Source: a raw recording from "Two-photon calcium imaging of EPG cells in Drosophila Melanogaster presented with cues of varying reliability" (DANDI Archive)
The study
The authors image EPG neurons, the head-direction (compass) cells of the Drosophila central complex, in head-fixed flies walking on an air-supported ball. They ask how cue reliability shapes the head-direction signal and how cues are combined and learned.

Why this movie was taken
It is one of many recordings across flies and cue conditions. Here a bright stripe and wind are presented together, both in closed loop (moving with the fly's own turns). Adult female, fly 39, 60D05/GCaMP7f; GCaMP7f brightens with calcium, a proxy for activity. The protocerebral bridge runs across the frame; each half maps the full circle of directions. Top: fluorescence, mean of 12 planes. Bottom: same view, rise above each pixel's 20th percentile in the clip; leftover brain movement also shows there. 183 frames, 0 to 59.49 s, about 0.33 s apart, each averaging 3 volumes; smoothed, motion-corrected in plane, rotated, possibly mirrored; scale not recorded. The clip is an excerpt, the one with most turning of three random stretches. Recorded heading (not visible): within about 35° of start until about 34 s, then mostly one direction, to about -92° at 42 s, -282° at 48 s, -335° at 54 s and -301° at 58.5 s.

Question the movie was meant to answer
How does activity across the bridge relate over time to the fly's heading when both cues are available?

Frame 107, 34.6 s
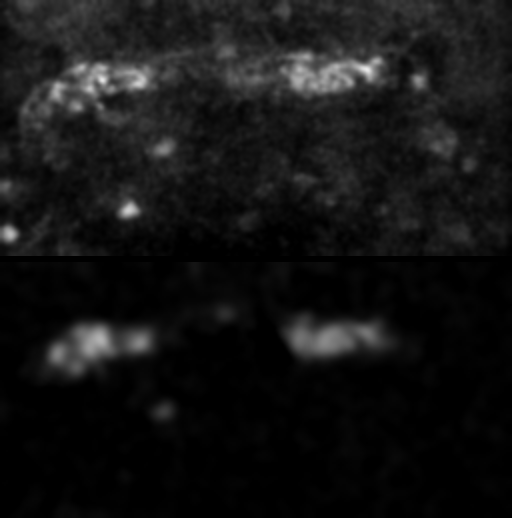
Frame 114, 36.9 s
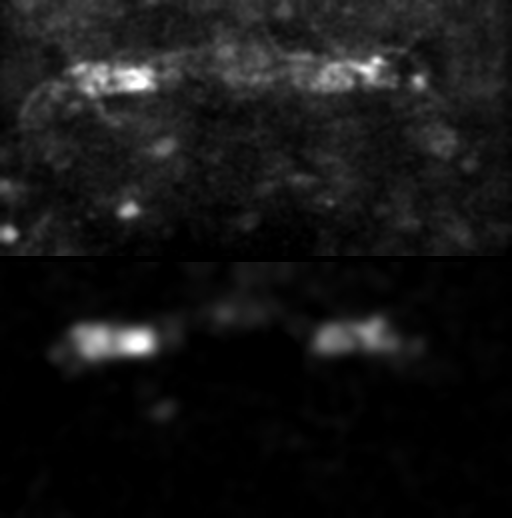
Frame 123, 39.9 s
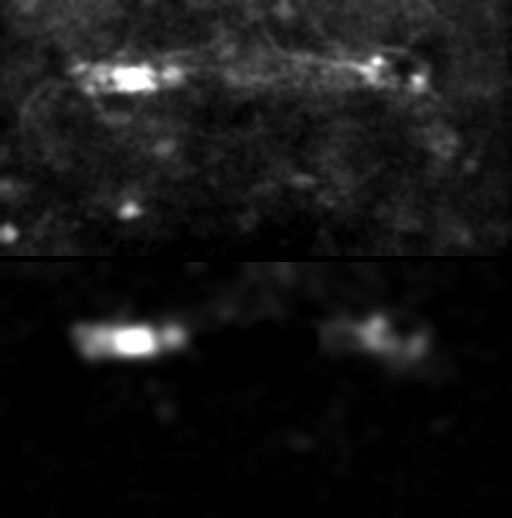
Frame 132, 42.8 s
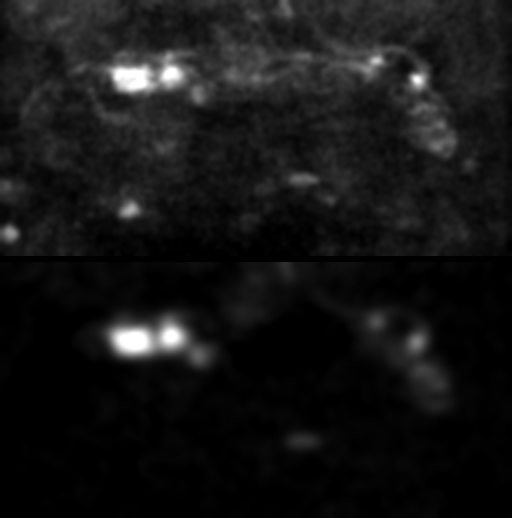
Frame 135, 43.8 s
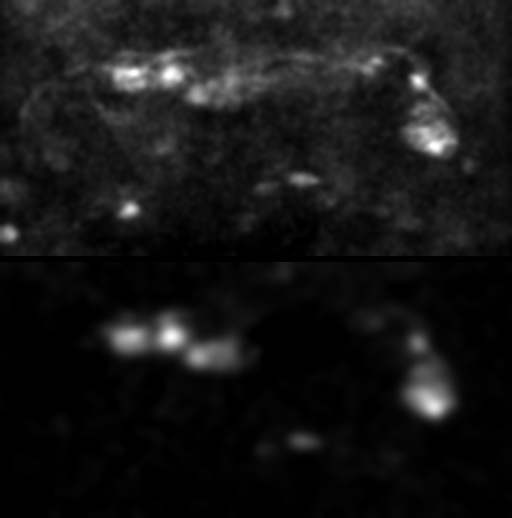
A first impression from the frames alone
The compass runs 40 to 80° ahead of the fly for about ten seconds, then comes back into register during the fast turn. Seen: from 34.0 to 34.6 s a new arc-half patch lights up, the arc tip empties and the opposite copy shifts with it. The shift continues in steps to 42 s, then slows from about 44 to 46 s. From the record: heading changes smoothly near 34 s and makes its fast turn only after about 42 s. Notes estimate a lead of up to about 80° that is gone by 46 s. Because both copies move together, this is a real change of ring state and not a local brightness effect. With two reliable closed-loop cues, such a long mismatch is unexpected. Inference: weak anchoring followed by cue correction, over-strong turning input (including attempted turns that the ball does not register), or a distorted heading-to-bridge map.

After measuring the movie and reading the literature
Fly compass transiently overshoots the recorded turn
In one turn of one fly, the activity bump that marks direction moved about 60 degrees further than the ball record says the fly had turned, and came back into line during the fast part of the turn; why is untested.

What could not be tested comes first. The fly crosses the headings of interest once: none of 48 repeat visits falls in the event. Fine ball, stripe and wind traces are missing, so the cause is open.

What is seen is solid but is a single event. The EPG bump, copied in both halves of the bridge, should turn with the fly at constant offset. Relative to the first 33 s, it gets ahead of the recorded turn from about 32 s, is more than 40° ahead from 35.0 to 43.8 s, peaks near 70° at 40 s, and is level again by about 45-46 s. Each half shows it alone, under all normalisations, and without the saturated bins. Afterwards the offset is slightly negative, and it wandered by up to 44° between visits to one heading earlier, so the baseline is itself loose.

Could the processing have made it? The 12-plane average and three-volume averaging blur depth and about 0.3 s, or roughly 14° at 42°/s, too little and too brief. Focus drift between planes is not testable, but it would have to move both copies coherently. In-plane motion is under 1 px. The excerpt was chosen for having the most turning, which favours seeing such swings, and its start sets the zero of heading. A single timing shift does not remove the event.

Two accounts are about equally good. The bump already moved 1.67 times the recorded heading before the event, and a one-harmonic warp of the heading-to-ring map, alike in both halves, halves the error. That suggests a stretched map. But fitted without the event, the warp predicts only 12-27° at 34.5-39 s, where 36-65° is seen. The abrupt onset therefore favours slip, later corrected by the cues. A constant over-strong turning signal fits poorly. Unregistered attempted turns remain possible.

In the other two both-cue movies the same form appears in neither, though both have large offset changes: lasting in fly 38, and differing between visits to one heading in fly 34. No single-cue movie gave a usable control (0 of 3).

The source paper (PMC12321575, opened) makes offset scatter its measure of accuracy and discusses conflicting cue offsets; PMC5440168 (opened) mentions low-frequency shifts between EPG phase and heading in darkness. What is left as new is the time course of one such shift under two closed-loop cues. I would treat it as ordinary offset variability until offset is plotted against heading for the full 10-minute block.

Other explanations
1. Slip then cue correction, about 38%. For: abrupt 34-35 s onset not predicted by the held-out warp; time-varying offset in fly 34; lasting offset in fly 38. Against: excess movement before 33 s predicts part of the lead.
2. Attempted turns or leg slip unseen by the ball, about 8% as sole cause. Not testable; does not itself explain the return.
3. Constant over-strong turning input with leak to the cue, about 4%. The fit is poor (17.9°) and degenerates to gain 0.70 without effective leak.
4. Bridge-coordinate distortion, about 4% as sole cause. Mirror-symmetric anatomy would give opposite errors in the halves; both lead alike. It does add left-right disagreement.
5. Timing error between imaging and heading, about 3%. Shifts of -3 to +6.5 s leave a maximum error of 51° or more at unit gain. A locally variable timing error is not excluded.
6. LOWESS smoothing of heading (Methods), about 2%. Records still jump 33° or more in 1.5 s.
7. Anticipation of the fast turn, about 1%. One event; the slow turn was already under way.

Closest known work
Nearest: PMC12321575 (opened): same data set; offset scatter, cue conflict and plastic cue inputs. Left as new: only the time course of one event.
PMC5440168 (opened): EPG phase tracks heading in darkness with drift and 'larger, low frequency shifts between the two'. Same kind of mismatch; here with two closed-loop cues and a return.
PMC9286743 (opened): notes that the fly's velocity gain is flat below about 60°/s, i.e. too little bump motion, opposite to this event at about 5°/s.
PMC5328262 (opened): learned mapping of a 270° arena onto the whole ring; here the arena is 360°.
PMC10060160 (abstract only): drift and reorientation in head-direction cells.

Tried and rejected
Timing shift, constant gain error, leaky constant-gain integrator; period, normalisation, one-half-only effects; saturation; splice and in-plane drift; two-harmonic warp. Prediction of the held-out event by a one-harmonic warp: only partly successful. Wind-only movie of the same fly: phase untrackable. Focus drift not testable from the plane average.

